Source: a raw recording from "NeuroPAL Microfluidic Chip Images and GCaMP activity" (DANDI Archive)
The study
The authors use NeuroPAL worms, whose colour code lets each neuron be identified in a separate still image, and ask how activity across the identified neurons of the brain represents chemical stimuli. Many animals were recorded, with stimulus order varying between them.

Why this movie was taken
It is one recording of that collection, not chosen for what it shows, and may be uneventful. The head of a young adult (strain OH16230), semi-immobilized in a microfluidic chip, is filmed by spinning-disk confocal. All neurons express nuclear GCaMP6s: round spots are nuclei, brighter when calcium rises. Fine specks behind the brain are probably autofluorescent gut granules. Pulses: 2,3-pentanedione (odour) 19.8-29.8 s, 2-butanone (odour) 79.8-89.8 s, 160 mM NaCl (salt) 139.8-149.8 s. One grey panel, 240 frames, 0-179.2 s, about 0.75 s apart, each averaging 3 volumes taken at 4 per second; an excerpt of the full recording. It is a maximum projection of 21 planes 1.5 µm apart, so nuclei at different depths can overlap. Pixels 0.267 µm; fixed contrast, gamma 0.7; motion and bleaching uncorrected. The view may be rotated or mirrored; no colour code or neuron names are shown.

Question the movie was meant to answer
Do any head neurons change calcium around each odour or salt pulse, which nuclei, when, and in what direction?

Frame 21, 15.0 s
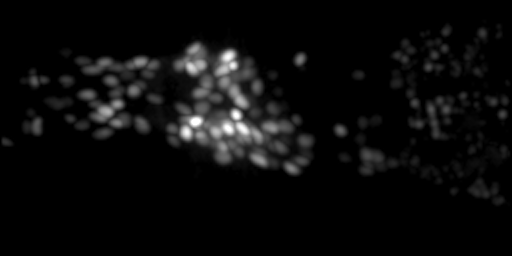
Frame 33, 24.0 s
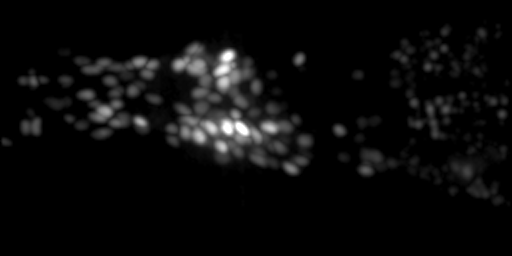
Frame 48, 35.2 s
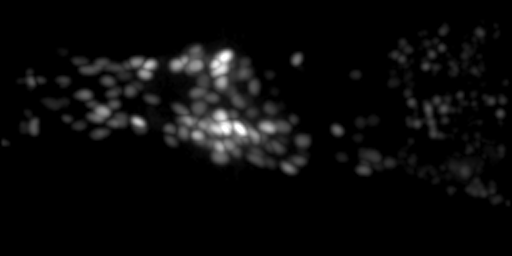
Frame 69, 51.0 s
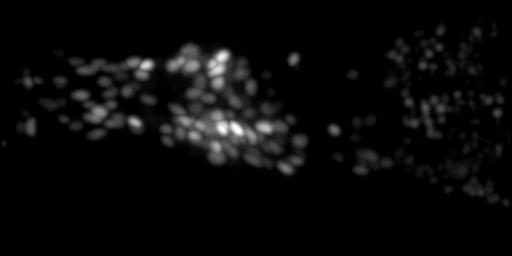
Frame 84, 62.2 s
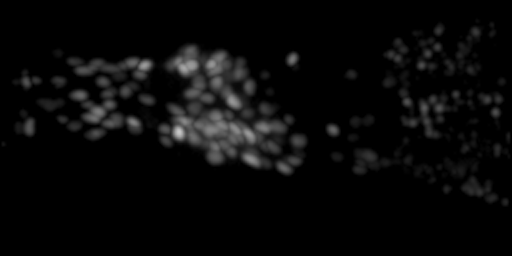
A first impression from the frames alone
A recurring sequence: mid-band neighbour brightens first, front burst cell flares a few seconds later, with or without odour. Frames show a second lobe beside the mid-band nucleus and a brighter cell behind the front neuron at 9.7 s, before the burst-cell flare at 13.5-20 s. The same local pattern is present at 87.0-91.5 s before the 93-100 s flare, and from 166.5 s before the 174.7-179 s flare. The mid-band gain near 30 s also precedes the slower 36-46 s burst. The notes treat these as separate events. Inference: a slow intrinsic sequence such as a head-motor or reorientation rhythm, which odour may bring forward rather than create. The flare near 117.7 s sits in the broad opposing state, so its precursor is hard to see.

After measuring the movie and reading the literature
One head neuron often brightens before its neighbour flares
In one held worm, a small head nucleus brightened 7 to 10 seconds before a nearby nucleus flared in three of five flares, two of them far from any odour pulse; the cells are unnamed and the cause untested, and slow head-bending motor neurons are one ordinary candidate.

The tests that would settle this, cell names, 3D volumes and the full recording, could not be run. What follows is one worm, one projection and five flares.

A held worm keeps cycling through motor states; here a forward-like group alternates with a reversal-like group, active about 14-60, 111-120 and 148-154 s. The reader noticed a smaller order inside this: a nucleus touching the mid-band nucleus brightens, then a cell near the front flares.

This holds for 3 of 5 flares. The touching nucleus starts rising at 6, 86 and 165 s and the front cell at 13.5, 93 and 174.75 s. Difference maps place the riser at the same spot (correlation 0.83-0.95). Over the clip it leads the burst cell by 6.75 s (r=0.49), and the lag survives dropping any one event.

It fails for the other two. The gain near 30 s is a different shape (0.18) mixed with a reversal-state nucleus and an odour-removal cell; the 118 s flare starts with a reversal and has no clear precursor. A rise of the riser component near 60 s is followed by no flare. The cell behind the front neuron does not predict the burst over the clip (p=0.41), and its 81 s rise follows butanone onset. The statistics are soft: 50 of 272 pairs reach p<=0.01, a left-out mixed component leads the burst more strongly (r=0.60), and the hypothesis was chosen on these data.

The rhythm does not need odour for the flares at 13.5 and 175 s, but odour may contribute to those at 36-46 and 93 s: an odour-removal cell rises 5 and 2 s before them. Odour bringing the order forward is untested.

An ordinary candidate is the head-bending motor circuit. In immobilized worms SMDD with RMED oscillate against SMDV with RMEV, about ten times slower than in motion, and a NeuroPAL chip study, the nearest paper, reports the same faster pair beside AVA/RME. Against this, riser and burst are uncorrelated rather than opposed at zero lag (0.03), and the burst appears at reversal onset, whereas SMD peaks are reported at reversal end. I give it 45%, and chance 30%.

In 1 of 3 comparable animals a pair leads by 6 s, but it was picked from 17 neighbours and two of its seven leading peaks have no flare within 3-10 s.

The maximum projection could merge two stacked nuclei into one riser. Averaging three volumes limits timing to 0.75 s, too small to create a 7 s lead. The excerpt cuts off the fifth flare and hides about 60 s of recording.

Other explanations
1. Chance order between slow independent cells, selected after looking (about 30%). For: 5 flares, 3 leads, one unfollowed lobe rise at 60 s, 50 of 272 pairs at p<=0.01, long-lead pairs in every movie. Against: stable lag when any one event is dropped.
2. Odour as a main driver (about 15% overall; likely contributor to the 36-46 and 93 s flares). For: butanone ON raises the cell behind at ~81 s; an odour-OFF cell (215,112) starts at 31.5 and 90.75 s, 5.25 and 2.25 s before burst onsets at 36.75 and 93 s; the lobe ramp at 86 s is itself inside the butanone pulse. Against: the 13.5 and 174.75 s flares occur without it.
3. Projection overlap (about 10% for the three accepted events; likely for the 30 s gain). Evidence: map correlations 0.83-0.95 versus 0.18, but depth is unseen, so two cells stacked at one position cannot be excluded.
4. Drift or focus artefact: unlikely. Drift about 10 px, a blurred frame 107, no duplicate frames; neighbouring nuclei do not change together.

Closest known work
Nearest: PMC13661047 (opened by passages): chip-held worms, chemical pulses, NeuroPAL names; AVA/RME plus a moderately faster anti-correlated SMDD/SMDV pair, and sequential activation of clusters. Left as new here: only a ~7 s lead of one unnamed nucleus over another in 3 of 5 flares.
PMC7014571 (opened by passages): SMDD+RMED and SMDV+RMEV antagonistic oscillators persisting in immobilized worms, ~10-fold slowed. Differs: identified cells, true antagonism, SMD peaks at reversal end.
PMC13246447 (opened by passages): ordered neural activity in reorientations, SAAV differing before ventral turns. Differs: moving worms, named cells.
PMC6325537, PMC4854516 (search openings only): RIA/head motor links; RME activity and head bending.

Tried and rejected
- Raw disc trace for the lobe: contaminated by a reversal-state nucleus, so demixing was used; demixing from other seeds was not run.
- The 30 s gain as the same precursor: rejected, map match 0.18; the 105 s bump as a precursor of the 118 s flare: not accepted, 0.52 at amplitude 0.17.
- The cell behind the front neuron as a precursor over the clip: failed, p=0.41.
- All-pairs scans: not specific.
- Matching pairs in other movies: suggestive in 1 of 3.
- First local registration script failed on a library argument.
- Not run: volumes, cell names, full recording (not supplied).

